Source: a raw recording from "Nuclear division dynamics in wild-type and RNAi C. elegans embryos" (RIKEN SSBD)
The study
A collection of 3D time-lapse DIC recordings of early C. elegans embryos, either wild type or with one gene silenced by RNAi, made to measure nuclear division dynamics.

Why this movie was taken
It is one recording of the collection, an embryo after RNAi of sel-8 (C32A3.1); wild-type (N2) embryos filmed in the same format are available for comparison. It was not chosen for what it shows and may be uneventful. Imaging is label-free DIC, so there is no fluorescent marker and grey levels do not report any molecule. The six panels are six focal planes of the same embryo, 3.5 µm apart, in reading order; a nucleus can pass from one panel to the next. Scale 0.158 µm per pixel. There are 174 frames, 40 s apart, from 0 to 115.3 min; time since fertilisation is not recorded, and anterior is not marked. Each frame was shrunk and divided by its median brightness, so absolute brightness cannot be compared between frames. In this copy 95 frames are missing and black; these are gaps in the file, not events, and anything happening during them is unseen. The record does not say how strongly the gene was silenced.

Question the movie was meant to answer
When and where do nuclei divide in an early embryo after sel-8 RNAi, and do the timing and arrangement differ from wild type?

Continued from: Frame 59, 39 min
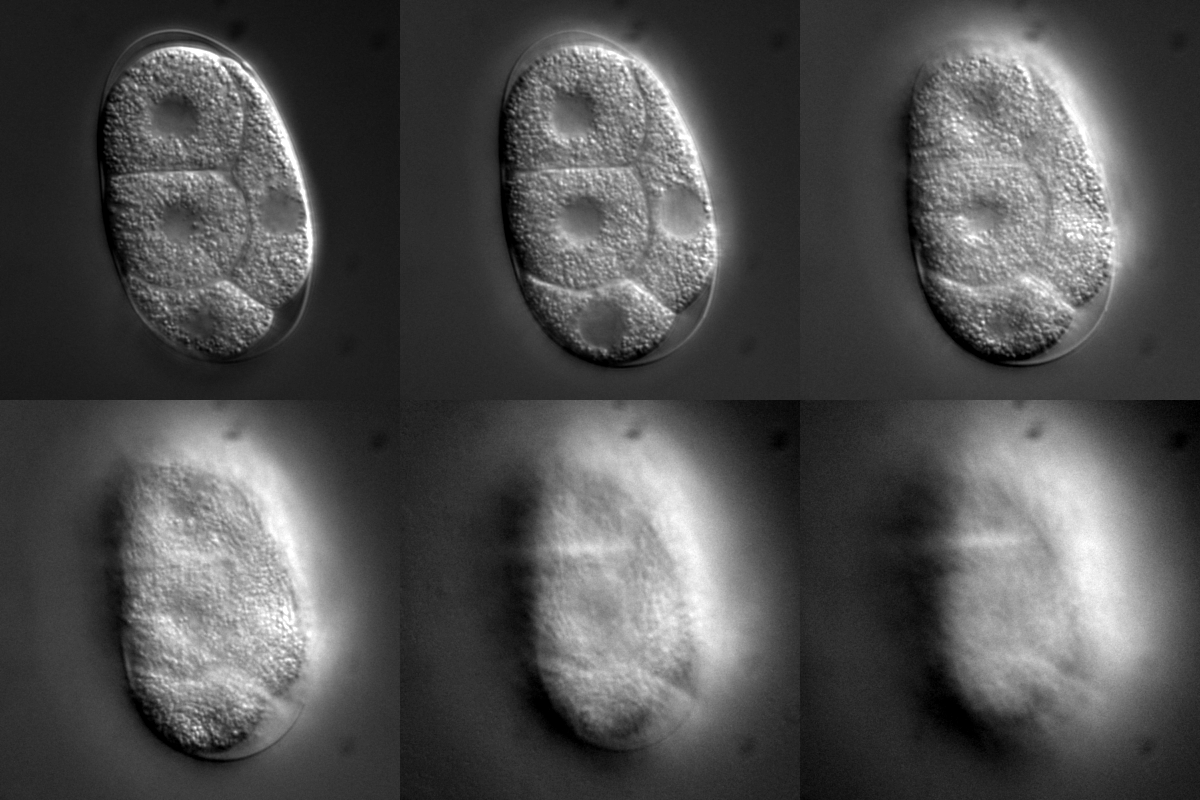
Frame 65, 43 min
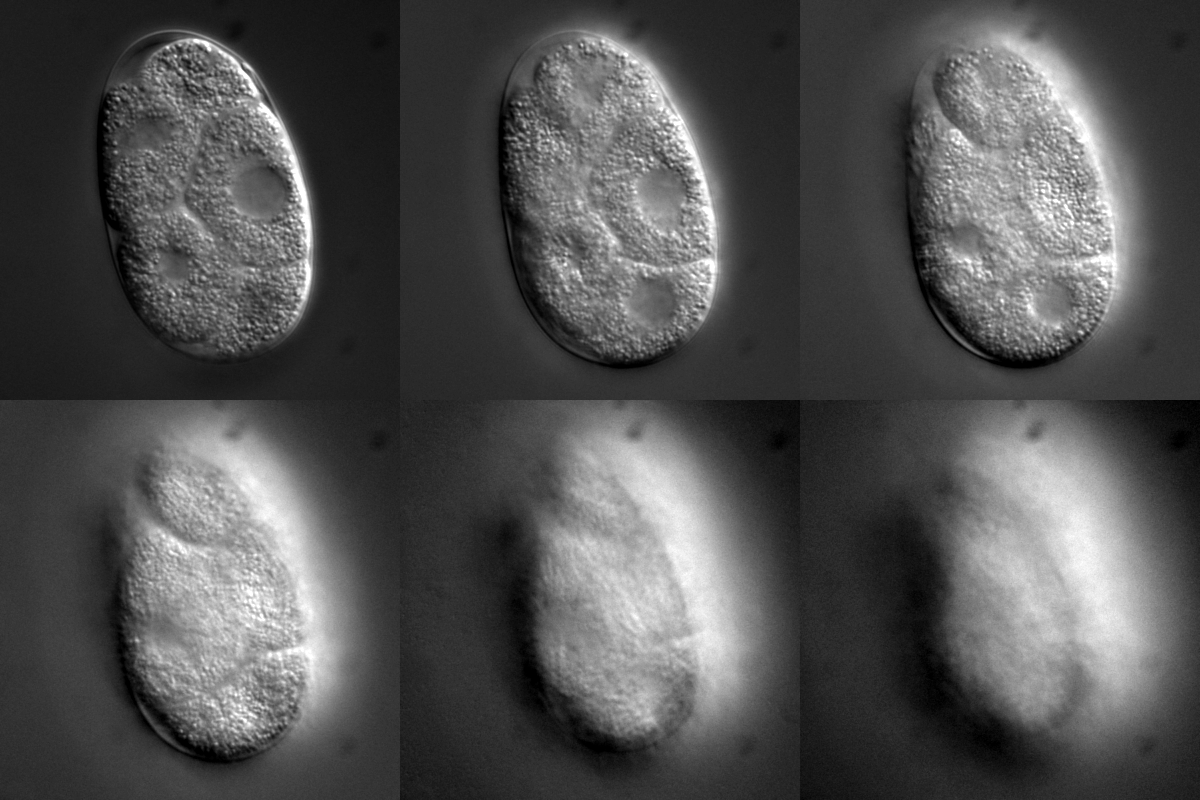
ABa and ABp have divided across the focal planes, bringing the embryo to six cells: four AB daughters, EMS and P2. At 40 min both parents still had small, ragged mitotic clear zones without furrows; cytokinesis fell in the following gap. By 43 min the anterior and posterior AB pairs each occupy different depths, supporting the end-on spindles inferred earlier.

The anterior daughters are also offset, with one filling the anterior tip in the middle planes and its sister lying farther back near the first plane. In wild type, chiral actomyosin flows skew these divisions to set left-right asymmetry, which positions AB descendants for a later Notch signal. Handedness is not secure without the focus direction.

EMS and P2 retain large, round nuclei, so they still lag. EMS has widened inward and P2 has slid ventrally against it, closing their cleft, probably as AB cells pushed and mitotic tension eased. The order looks normal, with no sel-8 effect evident.

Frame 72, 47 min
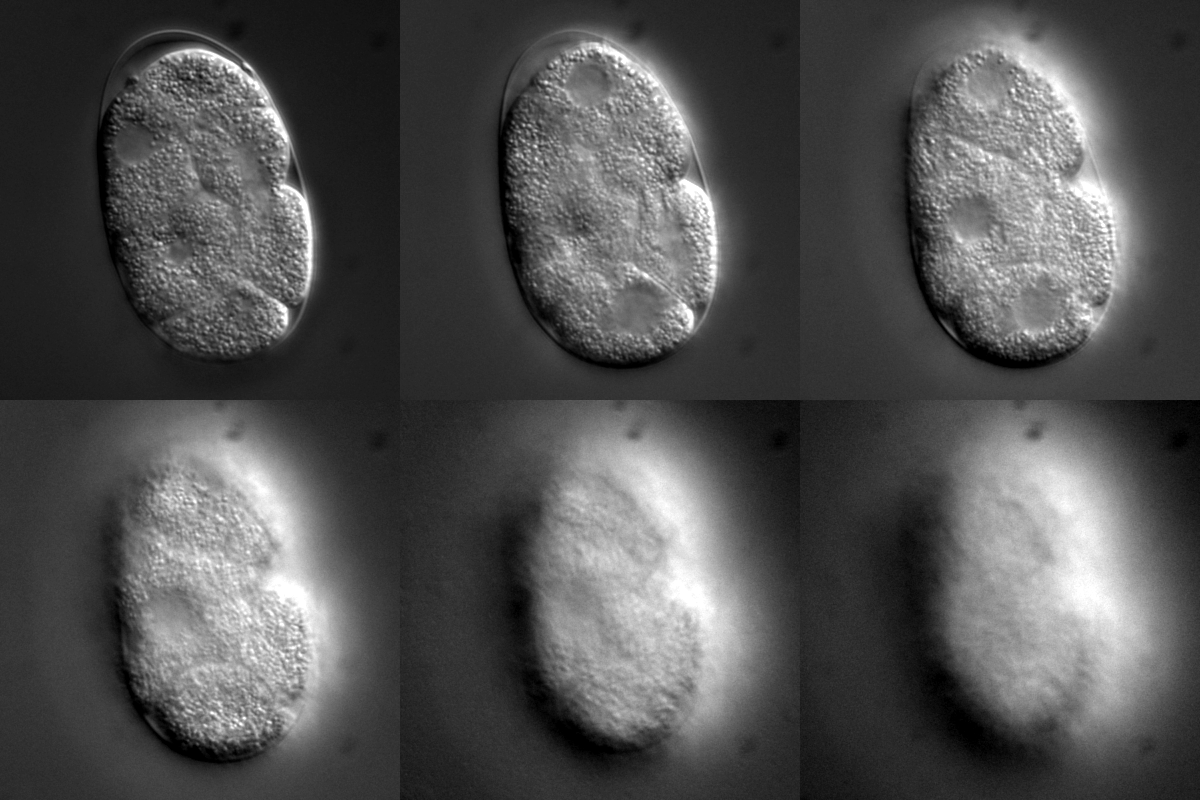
EMS has entered mitosis and is probably starting cytokinesis into anterior MS and posterior E, while P2 lags. Its large nucleus has been replaced by an elongated clear zone along the anterior–posterior axis, indicating a spindle past envelope breakdown. About 40 s later, clear regions lie anteriorly and posteriorly with a deep ventral notch between them, as expected for anaphase and furrowing. Deeper in, however, the notch meets the border with an anterior AB daughter, so cell rounding probably contributes, and separation is not shown.

In wild type, Wnt (MOM-2) and Src signals from P2 rotate the EMS spindle toward P2 and polarise E towards endoderm. The axis here fits that signalling. P2's nuclear zone has become broad and ragged-edged, perhaps approaching mitosis, but no furrow is visible. The AB daughters are in interphase with swelling nuclei.

The AB–EMS–P2 order looks normal. MS should later signal through Notch to AB descendants, where SEL-8 loss would matter.

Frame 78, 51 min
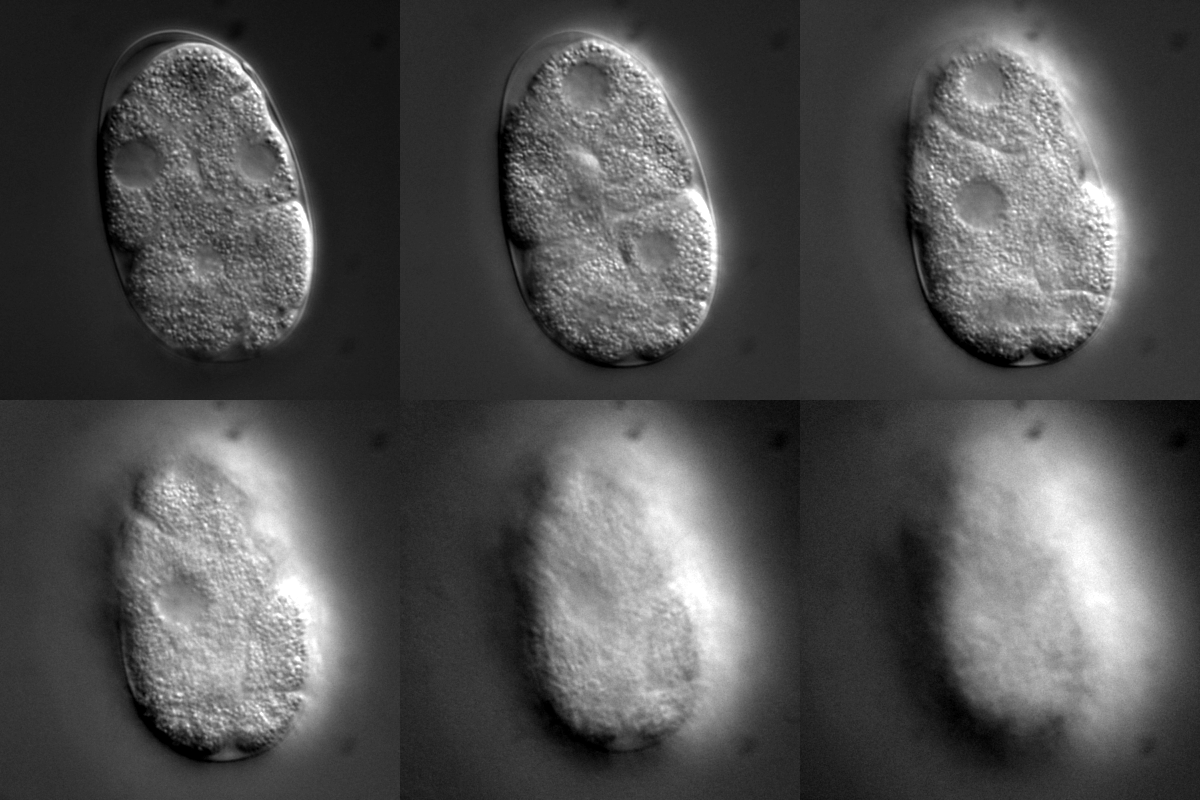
EMS has finished dividing and P2 has followed it into cytokinesis, taking the embryo from six cells toward eight. A membrane runs inward from the ventral notch, with a rounded nucleus on either side by 51 min: probably MS anteriorly and E posteriorly. This now supports reading the notch as largely EMS's cleavage furrow.

P2's ragged nuclear zone loses its outline by 49 min, then stretches obliquely into separated clear regions, as expected in anaphase. About 40 s later a furrow indents the posterior pole across several planes, though no complete membrane is visible. The ventral portion, next to E, looks smaller and is probably P3; the dorsal one is probably C. In wild type, MES-1/SRC-1 signalling at the EMS contact orients P2's polarity so that P3 forms beside E.

The visible AB nuclei have enlarged but remain intact, suggesting progress toward their next mitosis. EMS-before-P2 order looks normal, but does not test SEL-8-dependent transcription.

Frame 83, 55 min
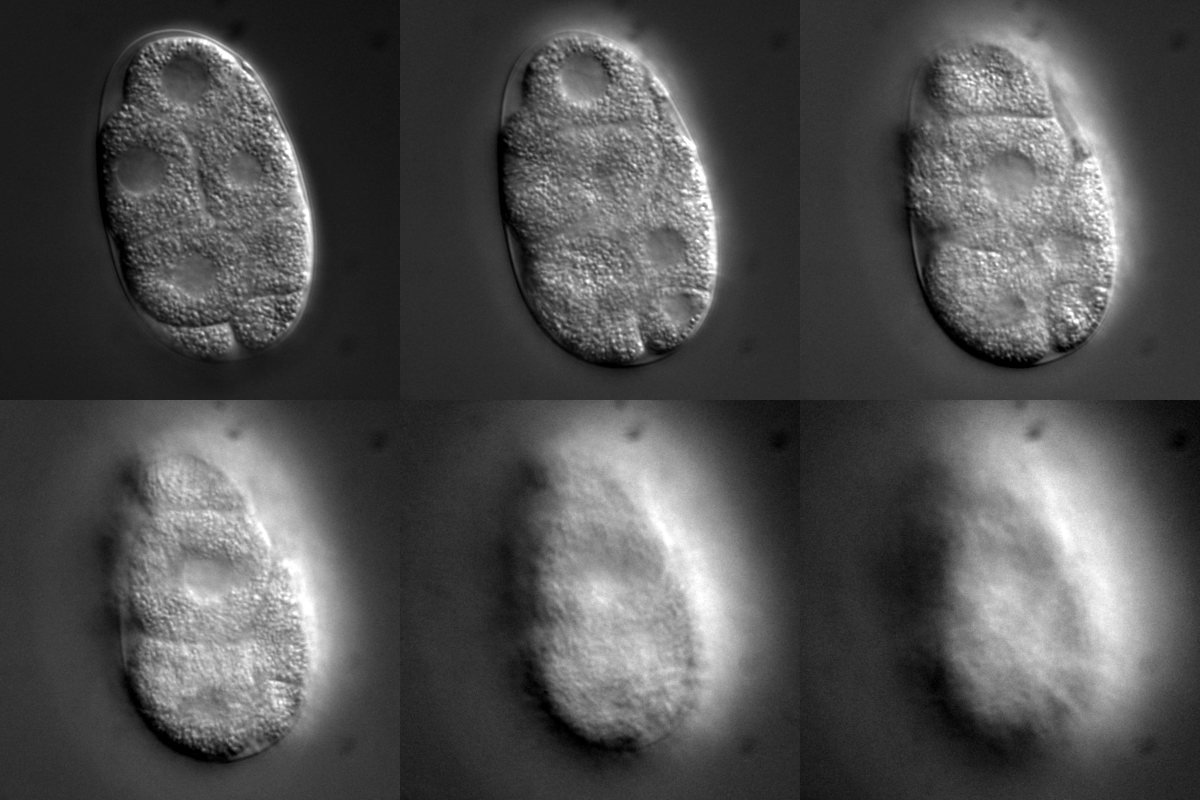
P2 has completed cytokinesis, so the embryo reaches the eight-cell stage: four AB daughters, MS, E, C and P3. By 53 min membranes isolate a small cell at the ventral posterior pole, and a nucleus is visible in it by 55 min. Its position beside E and its size support P3, with larger C dorsally. C's rounded nuclear zone lies deeper in.

The AB daughters keep intact, enlarged nuclei, so none has visibly entered its next mitosis. In the third and fourth planes, the AB cell in front of C, probably ABpl, spreads ventrally, its nucleus shifting ventrally and anteriorly. Its oblique border with the anterior AB cell straightens by 53 min. In wild type, ABpl moves ventrally at this stage as left-right asymmetry develops, helped by active cortical actomyosin; pushing by newborn C could contribute here.

The arrangement looks ordinary. MS now borders an AB cell in the first plane, but normal packing does not test the later SEL-8-dependent response.

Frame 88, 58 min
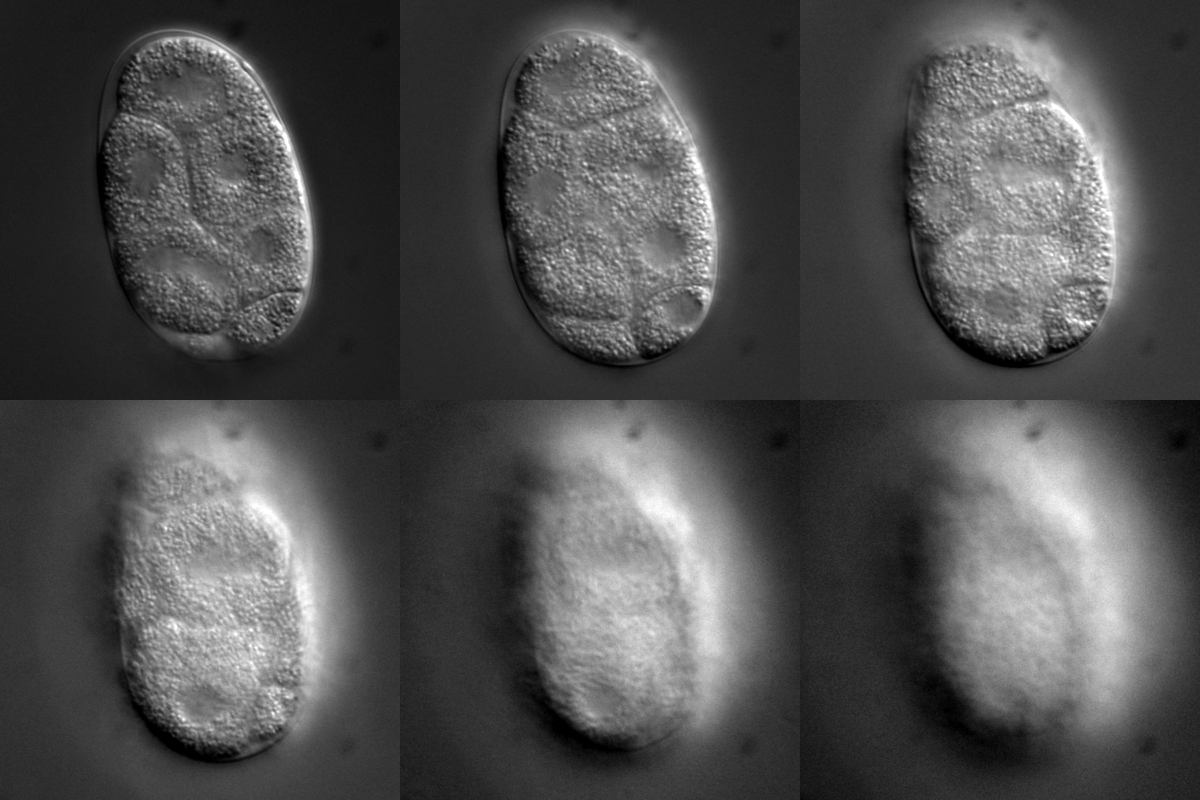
The four AB daughters enter mitosis almost together, while the EMS and P2 descendants lag. At 56 min the probable ABpl nucleus already looks flattened and ragged, while the other three remain rounder. By 58 min all four have lost their smooth outlines, probably as envelopes break down and yolk granules close in around spindles. The clear zones are elongated transversely in ABpl and obliquely in the posterior AB cell of the first plane, probably ABpr. No AB furrow is visible. E, P3 and C still have rounded nuclei; MS's is less distinct.

ABpl bulges ventrally and anteriorly, closing the notch beside it and tilting its border with the anterior AB cell again. Mitotic stiffening could add to its earlier ventral movement. C withdraws from the posterior pole in the first plane, leaving a fluid pocket, perhaps pushed deeper by rounding ABpr.

This AB-first order looks normal. Their daughters will include the cells that MS normally signals through Notch, so SEL-8's next known requirement still lies ahead.

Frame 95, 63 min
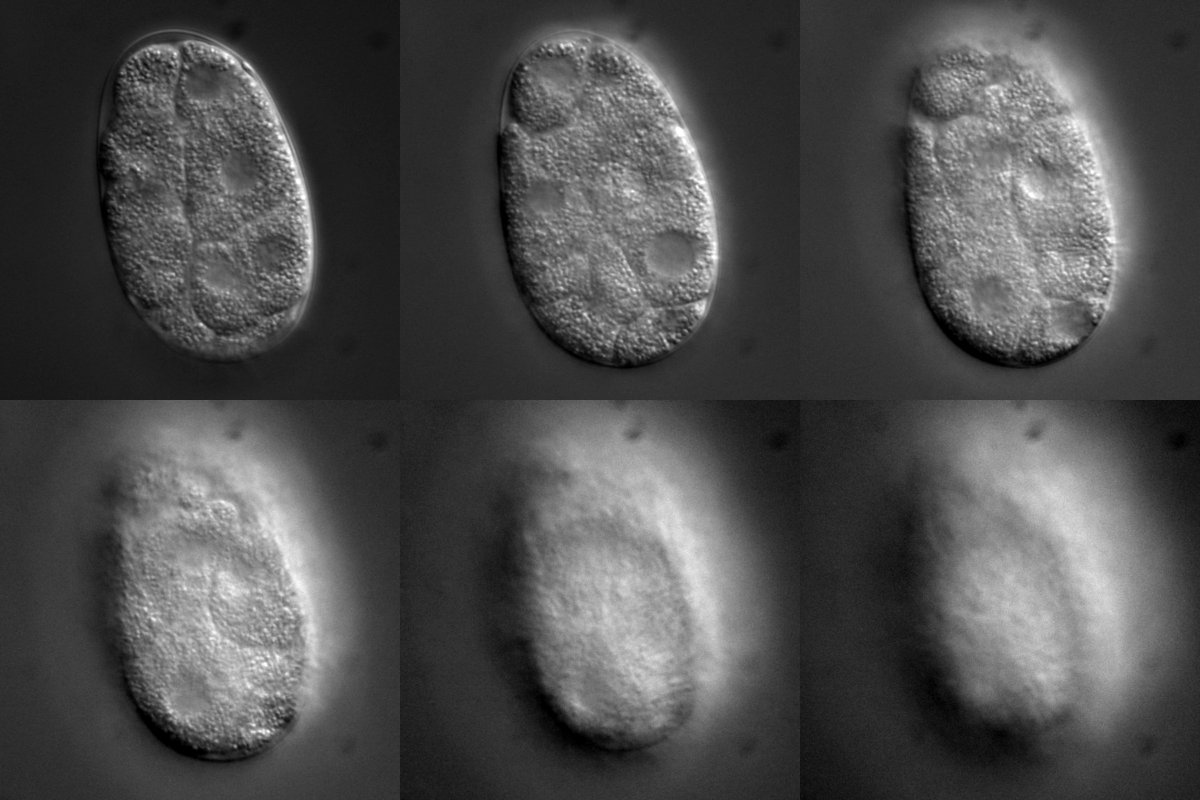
The AB daughters have finished their third-round division, taking the embryo from eight cells to about twelve, while MS, E, C and P3 still lag. At 59 min the AB spindle zones are elongated but uncut; by 61 min cytokinesis is well advanced, with a deep notch and membrane splitting the anterior tip cell and a short membrane appearing in the middle of ABpl. By 63 min two cells share the anterior tip, each with a nucleus, and a roughly longitudinal membrane with nuclei on both sides splits the former ABpl territory, consistent with its transverse spindle. A probable ABpr daughter has spread towards the posterior pole, filling the fluid pocket there. Not every one of the eight sisters can be traced.

E's nucleus is large and sharply outlined, and MS and C also retain rounded nuclei, so their cycles are slower but not visibly stalled. This AB round comes about 50 min after the first cleavage furrow, against 41–43 min in three wild-type embryos filmed the same way, so the sequence is normal but the pace is slower; a cooler stage could explain that without SEL-8.

In wild type, MS signals through GLP-1/Notch to two anterior AB granddaughters, ABalp and ABara, at about this stage. SEL-8 would act in their transcriptional response, which DIC cannot show.

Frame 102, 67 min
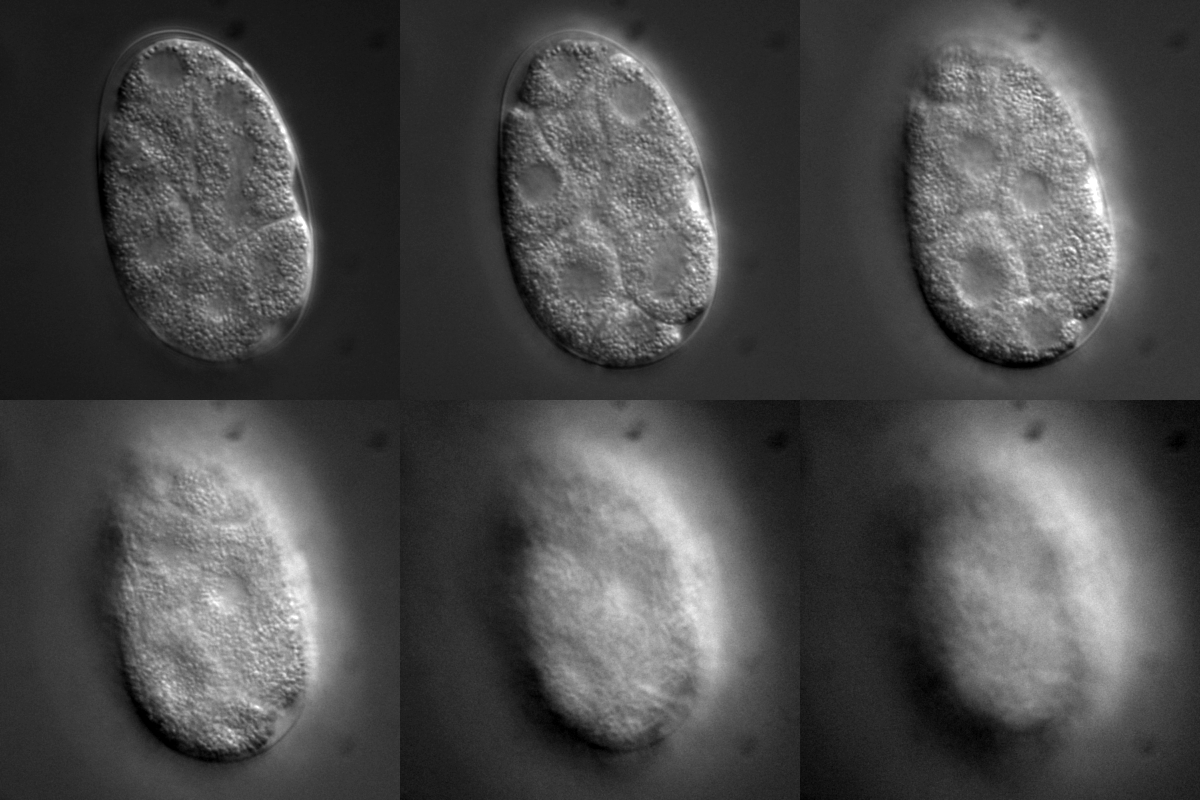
MS and E have entered mitosis close together, about one AB round behind the AB cells, with MS ahead. MS holds a long clear zone along the anterior–posterior axis, so its spindle is already stretched. By 67 min E's large, sharply outlined nucleus has become a broader oval clear zone with an indistinct edge, suggesting envelope breakdown. A fluid-filled ventral notch opens just anterior to the MS–E membrane, level with the middle of the MS spindle in the first plane, so it is probably the start of MS's cleavage furrow. E's rounding against MS likely widens it in the deeper planes; no new membrane crosses MS yet.

C's nuclear zone has enlarged and granules radiate around it, suggesting growing asters and approaching mitosis. P3's zone persists without division, consistent with its slower germline cycle. Visible AB nuclei are rounded and distinct, so these cells remain in interphase.

The AB, MS/E, C, P3 sequence still looks normal. MS's Notch signal to its AB targets would normally be acting around now, but this morphology cannot show whether SEL-8-dependent transcription follows.

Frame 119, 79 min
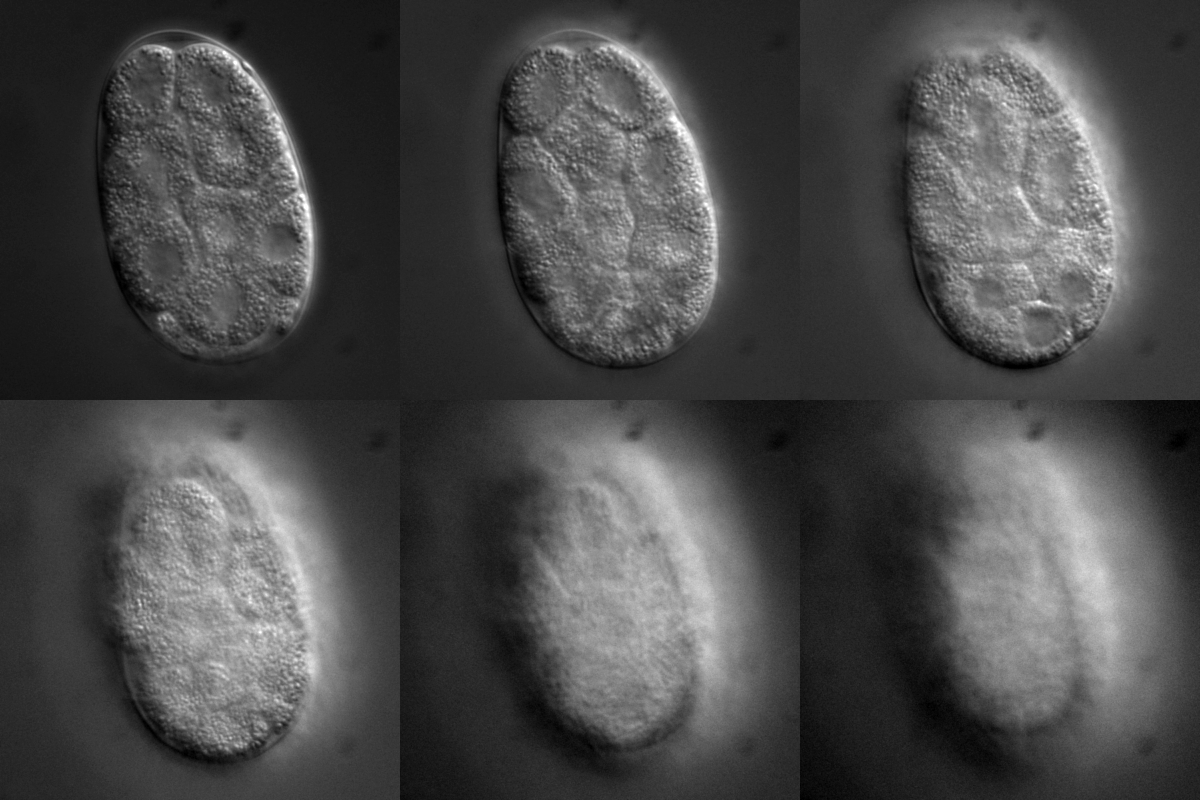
MS, E and C have divided in turn while P3 holds back, and the AB cells are entering their next mitosis. At 69 min two ventral furrows are open at once. The anterior one cuts MS, with a membrane running inward between two re-forming nuclear zones; the posterior one indents E. By 72 min a membrane separates MSa from MSp, each with a round nucleus, and the older MS–E border lies behind them. E's two daughters also hold rounded nuclei, at different depths, by 73 min.

C's ragged nuclear zone stretches into a longitudinal spindle zone by about 74 min. By 77 min a transverse membrane separates probable Ca from Cp, whose nucleus is distinct by 79 min. P3 keeps one round nucleus, fitting its slower germline cycle.

Between 77 and 79 min several AB nuclei become elongated or ragged, suggesting envelope breakdown. The anterior AB cells round apart, opening a polar notch, probably through mitotic cortical stiffening. With eight AB cells, this would be about 15 cells, though not all are visible. The order still looks normal; SEL-8-dependent fates remain untested.

